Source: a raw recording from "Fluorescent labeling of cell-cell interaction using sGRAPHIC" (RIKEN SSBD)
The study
SGRAPHIC is a split-GFP system for labelling the neighbours of cancer cells. Cancer cells secrete a C-terminal GFP fragment (sC-GR); tissue-resident cell lines display a GPI-anchored N-terminal fragment (N-GR) on their surface. GFP fluoresces only where the two fragments join.

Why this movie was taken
It is one of three live co-cultures pairing mouse cancer cells (MC-38 or E0771) with fibroblasts or hepatocytes, recorded to follow this labelling over time. Here E0771 breast cancer cells (sC-GR) and NIH3T3 fibroblasts (N-GR) were mixed 1:1. Blue: H2B-Azurite, E0771 nuclei. Red: H2B-mCherry, NIH3T3 nuclei. Green: reconstituted GFP. Confocal, 191 frames, 10 min apart (per the archive; no time stamps in the files), 0 to 31 h 40 min after imaging began, in a stage-top CO2 incubator. The delay between mixing and the first frame is unknown; no stimulus is recorded. Field 512 x 512 pixels, about 0.45 µm per pixel (inferred). Whether frames are single planes or projections is not recorded. Channels were lightly smoothed and shown at fixed contrast with gamma 0.8, without registration or bleach correction; the brightest areas are saturated, and brightness cannot be compared between movies.

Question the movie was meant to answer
Does reconstituted GFP signal change over time in this co-culture, and if so when, where and on which cells relative to the cancer cells?

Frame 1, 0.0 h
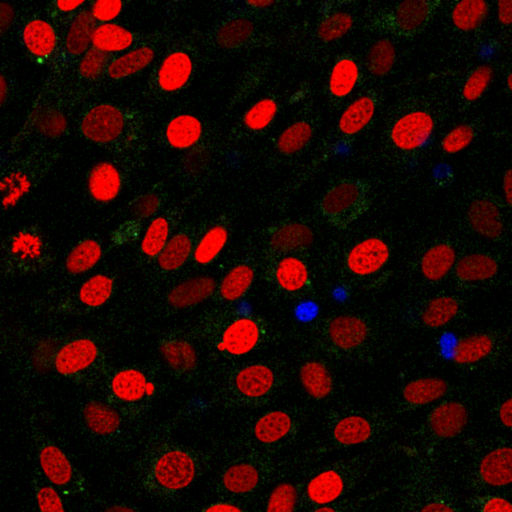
This co-culture turns contact or close proximity between two cell types into fluorescence. E0771 cancer cells secrete sC-GR, half of a split GFP, and NIH3T3 fibroblasts hold the other half, N-GR, on the outer membrane through a GPI anchor. A fibroblast should light up only where secreted fragment reaches and binds it. Local capture would favour close neighbours, while diffusion could spread the label further. In other split-GFP systems, joining and chromophore maturation take minutes to hours and are largely irreversible, so signal tends to accumulate.

At this point the fibroblasts form a dense, roughly aligned layer of oval H2B-mCherry nuclei, with expression differing widely between cells. They are cycling: two at one edge have condensed chromosomes, consistent with prometaphase. Only about ten Azurite nuclei appear, small and mostly dim, far fewer than a 1:1 mix predicts. The E0771 cells may be rounded on top of the layer and out of focus, poorly attached or weakly expressing.

Reconstituted GFP is barely established: a faint haze surrounds some fibroblast nuclei, with scattered bright puncta. The puncta could be early complexes, perhaps already endocytosed, but autofluorescence could explain both. Neither yet clusters clearly around cancer cells, so this is a near-baseline state.

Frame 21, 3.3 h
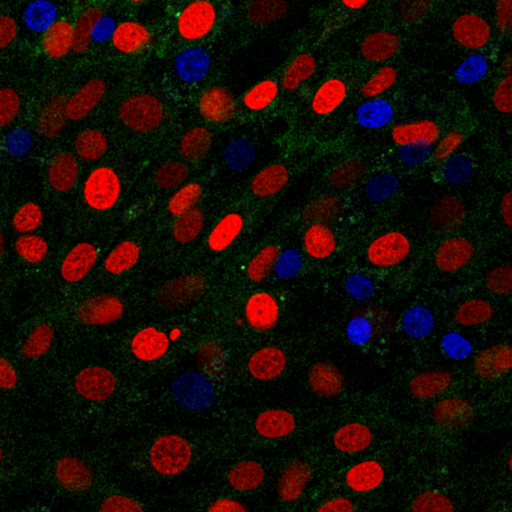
The E0771 cells are settling and spreading into the fibroblast layer. Small, dim Azurite nuclei enlarged and flattened mostly within the first two hours, and about sixteen broad, textured nuclei now lie among the fibroblasts. This supports the earlier idea that they began rounded above the layer, though a small focus change may contribute. They remain far fewer than the fibroblasts. At least one mitotic fibroblast has divided, leaving two compact daughter nuclei.

Reconstituted GFP lagged behind this spreading: diffuse signal became clear only from about 2.2 h and kept rising. It follows elongated fibroblast bodies, as expected for membrane-anchored N-GR, and is strongest in the upper part, where several cancer cells lie. Yet it also reaches fibroblasts with no visible cancer neighbour, so secreted sC-GR is probably diffusing before capture. The delay could reflect secretion plus chromophore maturation. Granules beside some E0771 nuclei also emit in the Azurite channel, so they may be autofluorescent.

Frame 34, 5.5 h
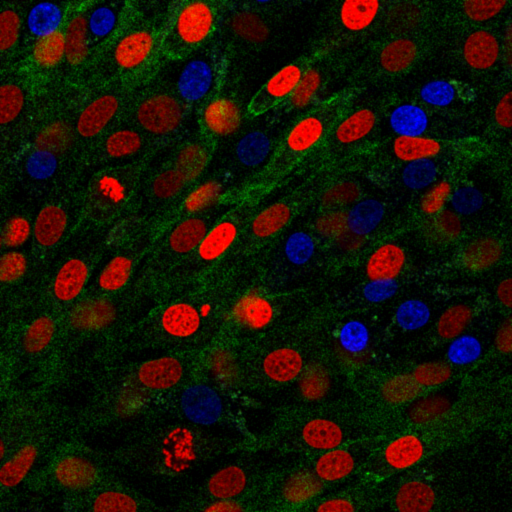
The fibroblasts keep accumulating reconstituted GFP, and the signal now looks like membrane labelling. It rose gradually, becoming more distinct after about 4.3 h, and resolves into fine streaks along fibroblast bodies. One fibroblast shows a thin continuous outline around its end, as expected for GPI-anchored N-GR capturing sC-GR. E0771 numbers stay near sixteen, so the rise probably reflects continued secretion, capture and chromophore maturation rather than more cancer cells.

Labelling is still strongest in the upper and central fibroblasts, yet it stays weak around much of the E0771 cluster at the right. Distance to a cancer nucleus therefore does not predict brightness by itself; uneven N-GR display, uneven secretion or focal height could contribute. Granules beside E0771 nuclei remain punctate, unlike this membrane signal, which fits autofluorescence.

The fibroblasts keep cycling and shifting along their shared axis. Two nuclei condensed: one passed from prophase-like at 4.8 h to a compact, plate-like chromosome mass, while the other, slower, has reached prometaphase.

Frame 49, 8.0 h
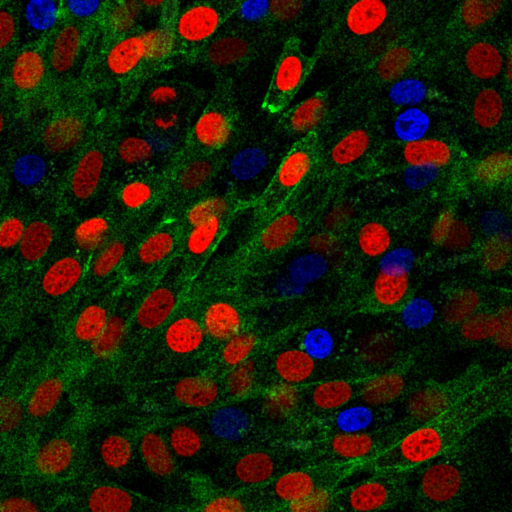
The fibroblasts are still accumulating reconstituted GFP, with sharper edges from about 7.2 h. Thin membrane outlines and processes now stand out on several cells, including fibroblasts with few E0771 nuclei nearby, which again favours diffusing sC-GR. Gaps around several Azurite nuclei stay dark, as expected if cancer cells secrete the fragment but display no N-GR.

The outlined fibroblast extended a process at one end while its opposite end shortened and brightened. Retraction probably folds and crowds labelled membrane there, so this bright spot need not mean extra capture.

E0771 cells crawl through the layer: one travelled roughly 50 µm, mostly between 6.0 and 7.2 h. Such movement would shift the secretion sources and may blur any link between brightness and current neighbours.

Both earlier mitotic fibroblasts divided, at about 6.3 and 6.7 h. A third reached anaphase by 8.0 h; its rounded body appears GFP-poor, perhaps because rounding moves membrane out of focus.

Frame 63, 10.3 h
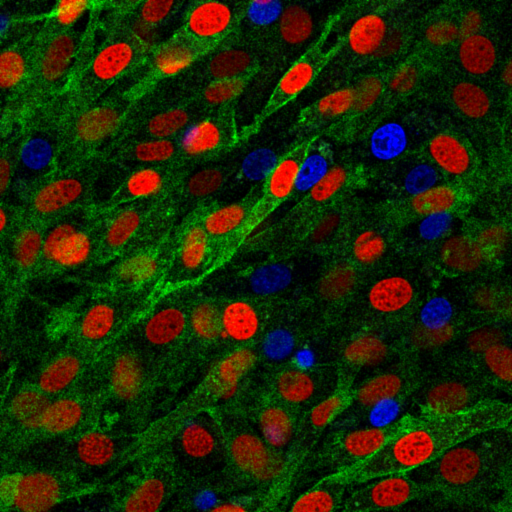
The fibroblasts keep accumulating reconstituted GFP, now increasingly along elongated bodies and processes. In a central fibroblast the outline sharpened from about 8.8 h, and the body and its lengthening process were brighter by 9.5 h. An E0771 nucleus crawled roughly 55 µm, fastest between 8.3 and 8.8 h, and lay directly beside this fibroblast's nucleus only at 10.0 h. Brightening therefore began before that close pairing, although unlabelled E0771 cytoplasm could have touched earlier, and a dimmer E0771 nucleus was already nearby. Sustained capture of sC-GR, helped by thin processes stacking membrane, probably explains this better than a new contact. Signal remains weak around much of the right-hand E0771 cluster.

The fibroblast that had retracted re-extended from about 9.5 h as its bright tip faded, supporting membrane crowding there.

The anaphase fibroblast completed division, and its daughters now have oval interphase nuclei. One E0771 nucleus shrank after 9.5 h while staying bright; pyknosis, mitotic condensation or movement out of focus remain possible.

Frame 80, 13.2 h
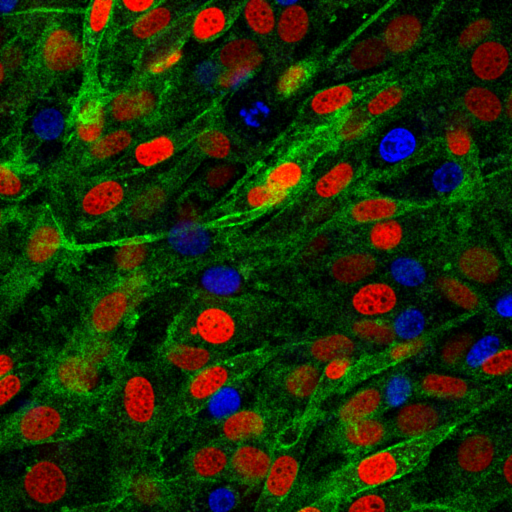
The fibroblasts keep their reconstituted GFP as their neighbours change, and the label is still gradually rising. The E0771 cell paired with the central fibroblast crawled roughly 60 µm away, yet that fibroblast stayed bright. This fits stable complexes on the membrane: the label records past exposure to sC-GR as well as current proximity.

The same fibroblast rebuilt its polarity. Its long trailing process thinned and was lost, while a new one emerged from about 11.7 h and grew fastest until 12.7 h, now reaching some 90 µm from the nucleus. It carries labelled membrane past a second E0771 nucleus, so a fibroblast can bring N-GR to distant cancer cells. The upper-left fibroblast brightened as it compacted beside an E0771 nucleus after 12.2 h; membrane crowding and local capture are both plausible.

An E0771 nucleus rounded by 12.7 h and is now in prometaphase inside a GFP-poor gap, showing that the cancer cells are cycling. The small bright E0771 nucleus vanished by 10.8 h without visible daughters; death with detachment or defocus remain possible.

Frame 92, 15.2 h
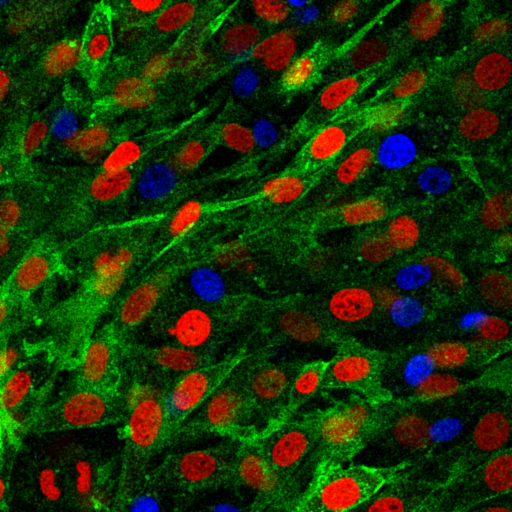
The fibroblasts keep gaining GFP slightly, but most local brightening now follows membrane movement. At left, one fibroblast nucleus crawled about 55 µm after 13.5 h, speeding up until it reached other fibroblasts. A broad, ruffled sheet stood out there only between 14.8 and 15.2 h. That is probably too fast for new GFP maturation alone; already labelled membrane spreading, overlapping or entering focus fits better. The lower-right fibroblast withdrew its long process, leaving a short, bright fringed end, again consistent with crowding.

Two nuclei separated within the central bright bundle, and the leftward process now joins the lower one, so I may have attributed changes in two overlapping fibroblasts to one.

The E0771 cell entered anaphase by 13.8 h and now has two interphase nuclei, adding a secretion source. A lower-left fibroblast went from prometaphase at 14.2 h to late anaphase or telophase. Its surroundings were already GFP-poor before mitosis, so low N-GR display or poor capture may contribute, not just rounding.

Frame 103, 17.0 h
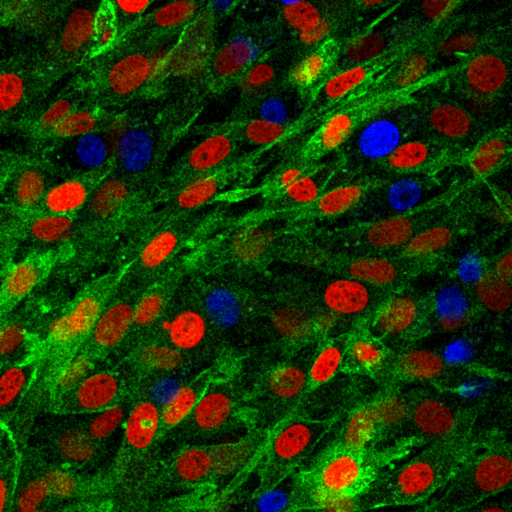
Labelled membrane is now redistributed faster than it is gained: overall GFP changed little, while fibroblasts carried existing label around. The left-hand ruffled sheet is probably a migrating cell's leading edge. It spread away from the central bundle until about 16.0 h, its nucleus followed roughly 20 µm, and the rear narrowed to a tail. Another nucleus left the same cluster the opposite way, travelling about 40 µm and slipping past a third. This supports spreading over new capture, and last time's incoming nucleus need not own the sheet.

The bundle's leftward process withdrew some 60 µm, leaving a short bright stub, consistent with membrane crowding. The lower-right fibroblast lost its fringed edge and brightened around its nucleus from 16.3 h; compaction or endocytosed complexes could explain this.

The compact upper-left fibroblast is probably dying. Its nucleus, about 130 µm² at 14.2 h and 80 µm² at 15.2 h, shrank to some 15 µm² by 17.0 h, while other fibroblast nuclei kept their size; its bright, hole-filled outline stayed sharp. Pyknosis fits better than defocus, without excluding it. The telophase fibroblast finished dividing. Two E0771 nuclei converged near the left-hand fibroblasts without an obvious GFP increase there.

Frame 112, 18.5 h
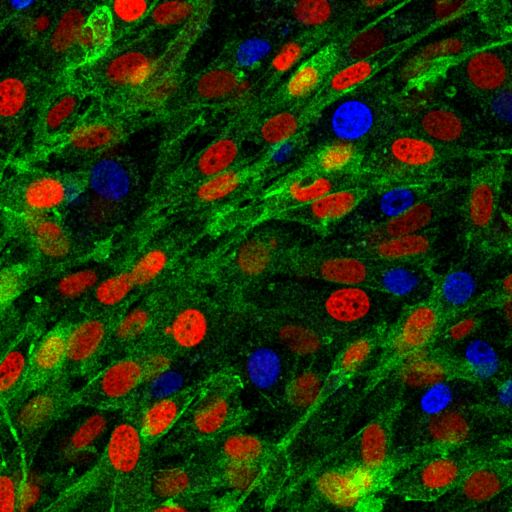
The fibroblasts are still redistributing label more than gaining it: overall reconstituted GFP changed little, while bright regions formed and dispersed as cells moved. In the lower right, membrane around several crowded nuclei opened into a band toward the upper-right E0771 nuclei, clearest at 17.3-17.7 h. Below it, a thin process became isolated as a neighbouring fibroblast nucleus crawled about 20 µm away, mostly after 17.7 h; tension along an adherent tail probably keeps it straight.

An E0771 cell moved roughly 30 µm beside that band, mainly between 17.7 and 18.3 h. The membrane reached this area first, and no bright rim formed around the newcomer, so cancer-cell arrival does not quickly switch on labelling.

The central bundle lost its broad bright upper-right arm, and a ragged labelled end now lies farther out, consistent with retraction or cells separating. One fibroblast nucleus there, already cleft at 17.0 h, curved into a horseshoe; a GFP-lined arc crossed its notch at about 17.3 h, so a membrane fold or vacuole may be pressing on it, although neighbours could also squeeze it. The last shrunken piece of the upper-left fibroblast's nucleus faded by 18.2 h inside its persistent hole-filled outline, which further favours death.

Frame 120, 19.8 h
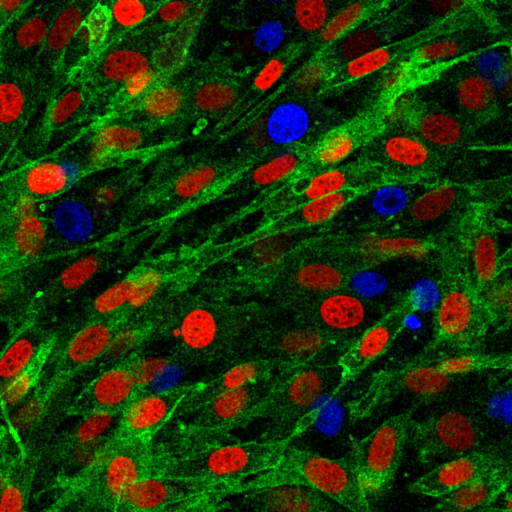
The fibroblasts are still rearranging label they already hold, with little overall gain in reconstituted GFP. Their broad central signal resolved into long, parallel processes from about 19.0 h, fitting elongation along the shared axis, though a small focal shift may contribute. The ragged upper-right end became a continuous band reaching a central fibroblast nucleus between 19.7 and 19.8 h, too fast for new capture and GFP maturation. It crosses space left by an E0771 cell that crawled about 30 µm away, accelerating after 19.3 h, so labelled membrane probably spread into the gap.

The horseshoe nucleus regained an oval shape by 19.0 h, and a GFP-lined ring now persists beside it. A vacuole or membrane fold may have indented it, an alternative to squeezing by neighbours.

The crowded lower-right bright spot dispersed, favouring compaction over endocytosis. Another E0771 cell travelled roughly 37 µm onto the thinning labelled tail. A small, intense Azurite body appeared by 19.7 h beside an E0771 nucleus, possibly pyknotic, but death is unproven.

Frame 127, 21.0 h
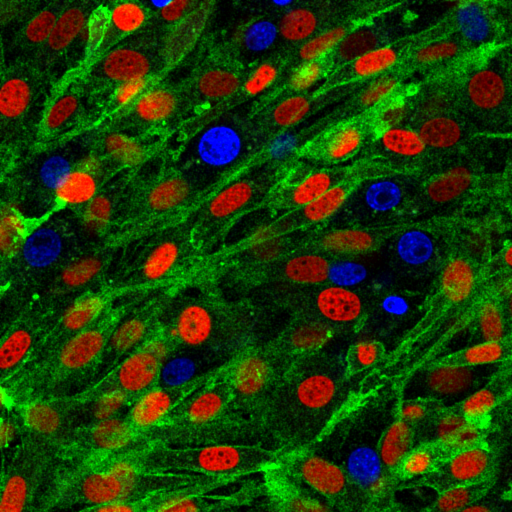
The fibroblasts are gaining reconstituted GFP again while they redistribute it. After a flat period, average GFP rose by roughly 15% between 19.8 and 21.0 h. Nuclear H2B-mCherry brightened too, though less, so a focal shift probably contributes, but continuing capture of sC-GR is likely as well.

At left, a fibroblast and an E0771 cell passed over one another; as they separated, bright membrane appeared by 20.3-20.7 h and stretched into a thick tether between two E0771 nuclei. The fibroblast nucleus was moving away from it, so a retracting, crowded tail is more likely than sudden capture, although local sC-GR could add signal.

The large central E0771 cell crawled about 32 µm along the fibroblast axis while fibroblast processes filled its wake. Small GFP-lined rings kept pace ahead of its nucleus from 20.2 h; this cell may be carrying, or have engulfed, fibroblast membrane. Ragged labelled membrane likewise occupies space left by a lower E0771 cell that moved about 27 µm.

The outlined fibroblast with the straight lower-right tail lost that process, and by 20.7 h its nucleus was small and compact; early death, mitotic rounding or defocus are possible. The intense Azurite body persisted and enlarged, making a small fragment less likely.

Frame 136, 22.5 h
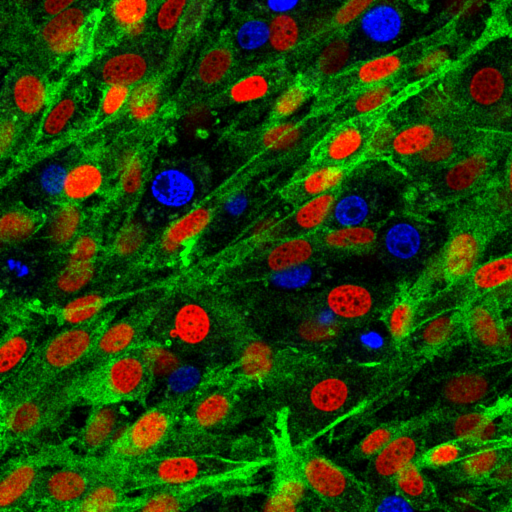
The fibroblasts are still gaining reconstituted GFP, by a further tenth or so since 21.0 h, while pulling labelled membrane into new shapes. The rise since 19.8 h reaches every quarter of the field, as expected if sC-GR spreads widely; nuclear mCherry brightened less, so focus probably explains only part. At left, the tether between E0771 cells thinned by 21.3 h and was gone by about 22.0 h, supporting a retracting tail. In the upper-right bundle, a ragged end became a long, thick process between 22.0 and 22.3 h, too fast for new GFP maturation.

Two E0771 nuclei crawled roughly 30 µm in the same direction along the layer. The larger left a GFP-poor gap only partly refilled; GFP-lined rings lagged within it, so my suggestion that the cell carried or engulfed them now looks weaker. Shed fibroblast membrane is a likelier guess.

The left-hand E0771 nucleus became coarse by 22.0 h and condensed into irregular clumps by 22.2 h, suggesting prometaphase, though apoptotic fragmentation remains possible. The intense Azurite body became smaller and irregular, favouring pyknosis without proving it. The compact outlined fibroblast disappeared without clear daughters, leaving death or defocus possible.

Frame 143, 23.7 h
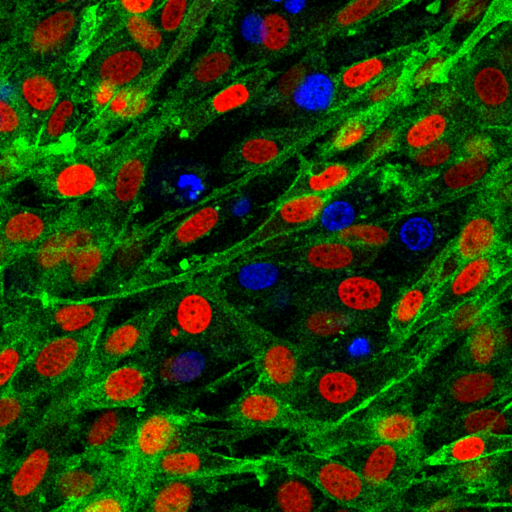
The fibroblasts are still mainly reshaping labelled membrane; average GFP dipped by nearly a fifth at 23.2 h and has only partly recovered, too quickly for turnover of stable complexes, so focus probably shifted. The upright lower process collapsed by 22.8 h, while the bright tip beside a central fibroblast flared at 22.7 h, then shrank to a small patch, consistent with retraction leaving membrane behind. At upper left, a bright clump formed mainly from 23.3 h, probably too fast for new capture plus maturation, so crowding fits better.

The large central E0771 cell entered mitosis. Its coarse chromatin at 22.7 h became irregular clumps by 22.8 h and remains unsegregated, consistent with prometaphase inside a GFP-poor gap. The earlier clumped left-hand nucleus instead faded without visible daughters, so its supposed prometaphase stays unconfirmed; defocus or death is possible.

Another E0771 cell crawled steadily about 40 µm along the upper bundle without acquiring a bright GFP rim. The fibroblast nucleus that was horseshoe-shaped earlier is notched again, with a GFP-lined ring in the notch from 23.2-23.3 h. Recurrence in one nucleus strengthens the idea that a vacuole or membrane fold indents it.

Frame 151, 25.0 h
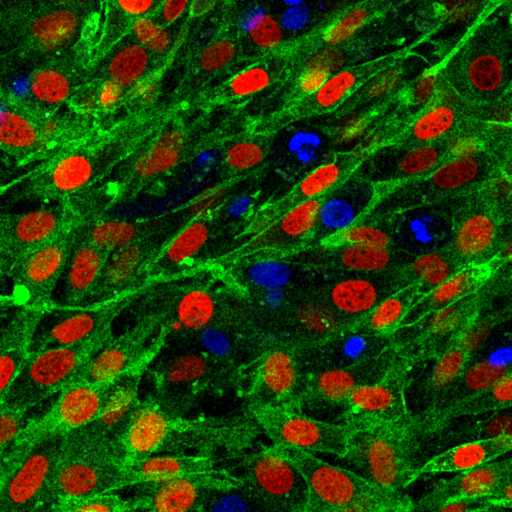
The cancer cells are dividing within the layer, while fibroblasts still mostly redistribute label. The E0771 cell from the upper bundle crawled about 25 µm, nearly all before 24.5 h, then stopped; its chromatin was coarse by 24.8 h and irregularly clumped by 25.0 h, consistent with prometaphase. Fibroblast membrane crossed this nucleus at 24.5 h, but a GFP-poor gap surrounds it now; mitotic rounding probably displaced its neighbours. A second E0771 nucleus, at right, went from prophase-like to clumped by 24.0 h and remains unsegregated.

The large central E0771 cell shows no anaphase more than two hours after condensing. From 24.0 h its GFP-poor body stretched along the fibroblast axis, faintly Azurite-positive as in other mitotic E0771 cells, and its chromatin dimmed at one end by 25.0 h. Free H2B-Azurite in the cytoplasm would explain the haze; mitotic arrest, death or chromatin leaving focus are possible.

Fibroblasts dispersed the upper-left clump by 24.2 h. One brightened at its tip by 24.8 h beside a long-present E0771 nucleus, favouring membrane crowding over new contact. The notched fibroblast nucleus regained its oval shape as its ring disappeared, supporting reversible indentation.

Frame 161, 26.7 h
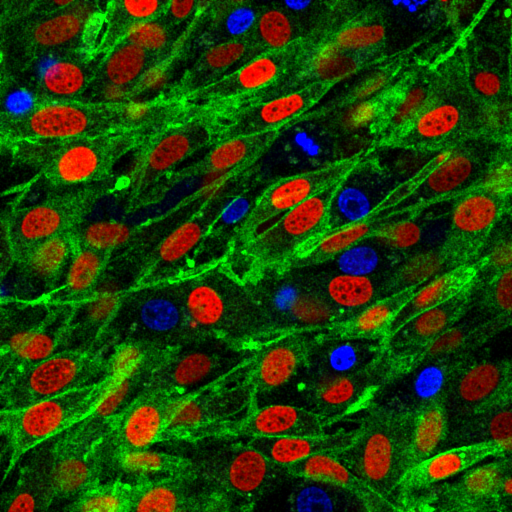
The fibroblasts are still mainly reshaping existing label, with no lasting overall gain: average GFP brightened across the field at 25.2-25.5 h, when ruffled labelled sheets stood out, then fell back by 25.8 h. That is too brief for capture and loss of label, so sheets entering and leaving focus fit better.

The E0771 cell beside the upper bundle aligned its clumped chromatin into a bar by 25.2-25.3 h, confirming progression from prometaphase to metaphase, but the plate remains undivided about an hour and a half later. The right-hand mitotic E0771 nucleus instead faded from 25.8 h without visible daughters, as the large central one did; rounding out of focus or death could explain both. An upper-right fibroblast condensed its chromosomes by 25.5 h and left one compact nucleus by 26.7 h, suggesting division with the sister unseen.

A lower-right fibroblast nucleus crawled about 40 µm away from a neighbour, fastest before 25.3 h. A bright labelled streak stayed nearly fixed behind it and thickened by 26.7 h, probably an adherent tail retracting or being shed.

One E0771 cell crawled about 35 µm inward from the right without gaining a bright GFP rim. The small, intense E0771 nucleus nearby expanded and rounded, now showing nucleoli-like spots, so pyknosis looks unlikely there.

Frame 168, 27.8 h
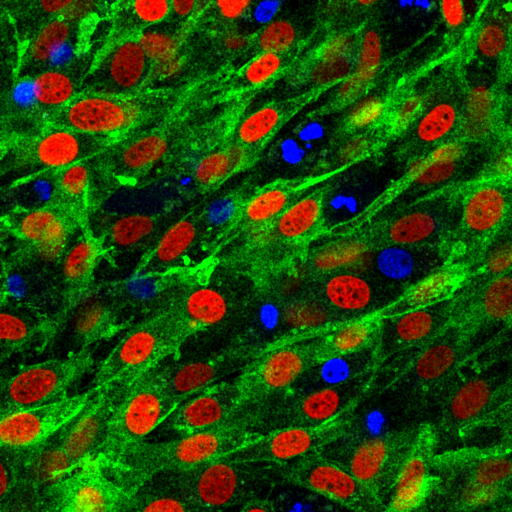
The cancer cells are still cycling, and one division looks irregular. The E0771 cell with the metaphase plate kept a small chromatin fragment off the plate at 27.0-27.2 h, then separated its chromatin at 27.3 h, roughly two hours after aligning it. By 27.8 h it holds two somewhat unequal, lobed masses with a small body between them. Anaphase with a misaligned chromosome and missegregation is likely, though fragmentation by cell death is not excluded. A neighbouring E0771 nucleus went from intact at 27.5 h to clumped at 27.7 h, consistent with prometaphase; another near the lower edge had clumped by 27.0 h. The upper-right fibroblast's second daughter came into view by 27.0-27.2 h, confirming its division.

The fibroblasts still mainly reshape their label, with no clear lasting GFP gain. The long process at left persisted to 27.5 h and then faded along its outer length by 27.8 h, leaving a thicker bright clump at its inner end; retraction or leaving focus are both possible. The lower-right streak thinned within 10 min and then dispersed, making shed membrane less likely than a tail still attached to its cell.

An E0771 cell there crawled steadily about 30 µm without a bright GFP rim. Its nucleus narrowed after 27.5 h; squeezing, condensation or defocus could explain this.

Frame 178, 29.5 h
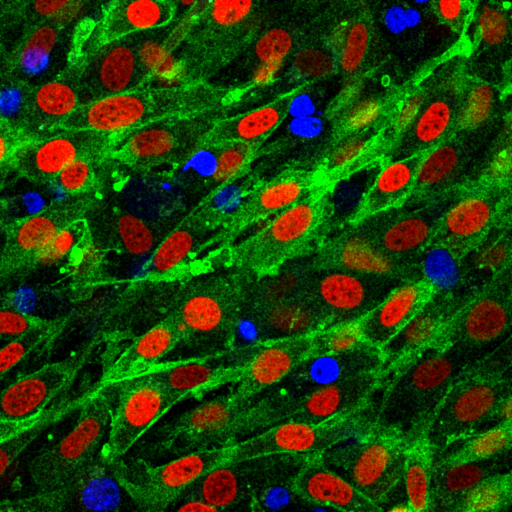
The irregular E0771 division has ended as mitosis rather than cell death: its unequal chromatin masses rounded and decondensed into two nuclei by 28.7 h, with small Azurite bodies beside them, probably micronuclei from missegregated chromosomes. The nuclei then drew together and now touch, so failed cytokinesis is possible, but the cell boundary is unlabelled.

Its neighbour aligned its chromatin into a plate by 28.3-28.7 h, then the plate shrank and was gone by 29.5 h, while a faintly Azurite-positive, GFP-poor body stayed in place. The large central E0771 cell that condensed at 22.8 h seems to have left a similar body: granule-filled, equally hazy with Azurite, and now widening and rounding without a clear nucleus inside. Chromatin lying out of focus may explain both, but prolonged arrest or death remains possible.

The fibroblasts still mainly move label. The long left-hand process reappeared along its old line by 28.2-28.5 h, so its brief fading was probably a focus change rather than withdrawal. One nucleus advanced about 25 µm toward the mitotic gap, fastest between 28.7 and 29.0 h, and labelled membrane now frames it. The overlying process broadened into ruffled sheets, so crowding is likely, although local sC-GR capture could contribute. Another E0771 cell crawled about 20 µm without gaining a continuous bright rim.

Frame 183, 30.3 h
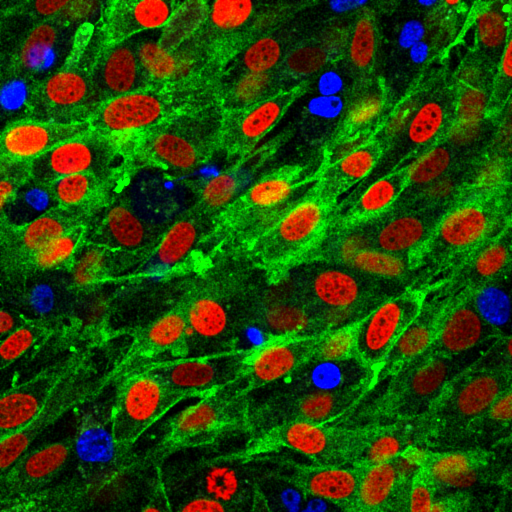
The fibroblasts are closing a space left by a cancer cell while still mainly reshaping existing label, with no clear overall GFP gain. The GFP-poor body where the E0771 mitotic plate vanished narrowed to a sliver by 30.0 h and was gone by 30.2 h. Labelled membrane filled its place, and a bright fibroblast nucleus appeared beside it at 30.2 h, probably moving into the focal plane. The cancer cell was probably lifted or squeezed out of the layer; no daughters appeared, so death remains possible.

The two nuclei from the irregular E0771 division moved about 12-16 µm together, still touching, which fits a shared cytoplasm without proving failed cytokinesis.

At right, an E0771 cell crawled steadily about 30 µm without a bright rim, while labelled fibroblast processes extended into its wake. The left-hand bright clump flared by 29.7 h and dispersed by 30.3 h, favouring transient membrane crowding.

A lower fibroblast condensed its chromosomes by 30.2 h and formed a prometaphase-like ring by 30.3 h.

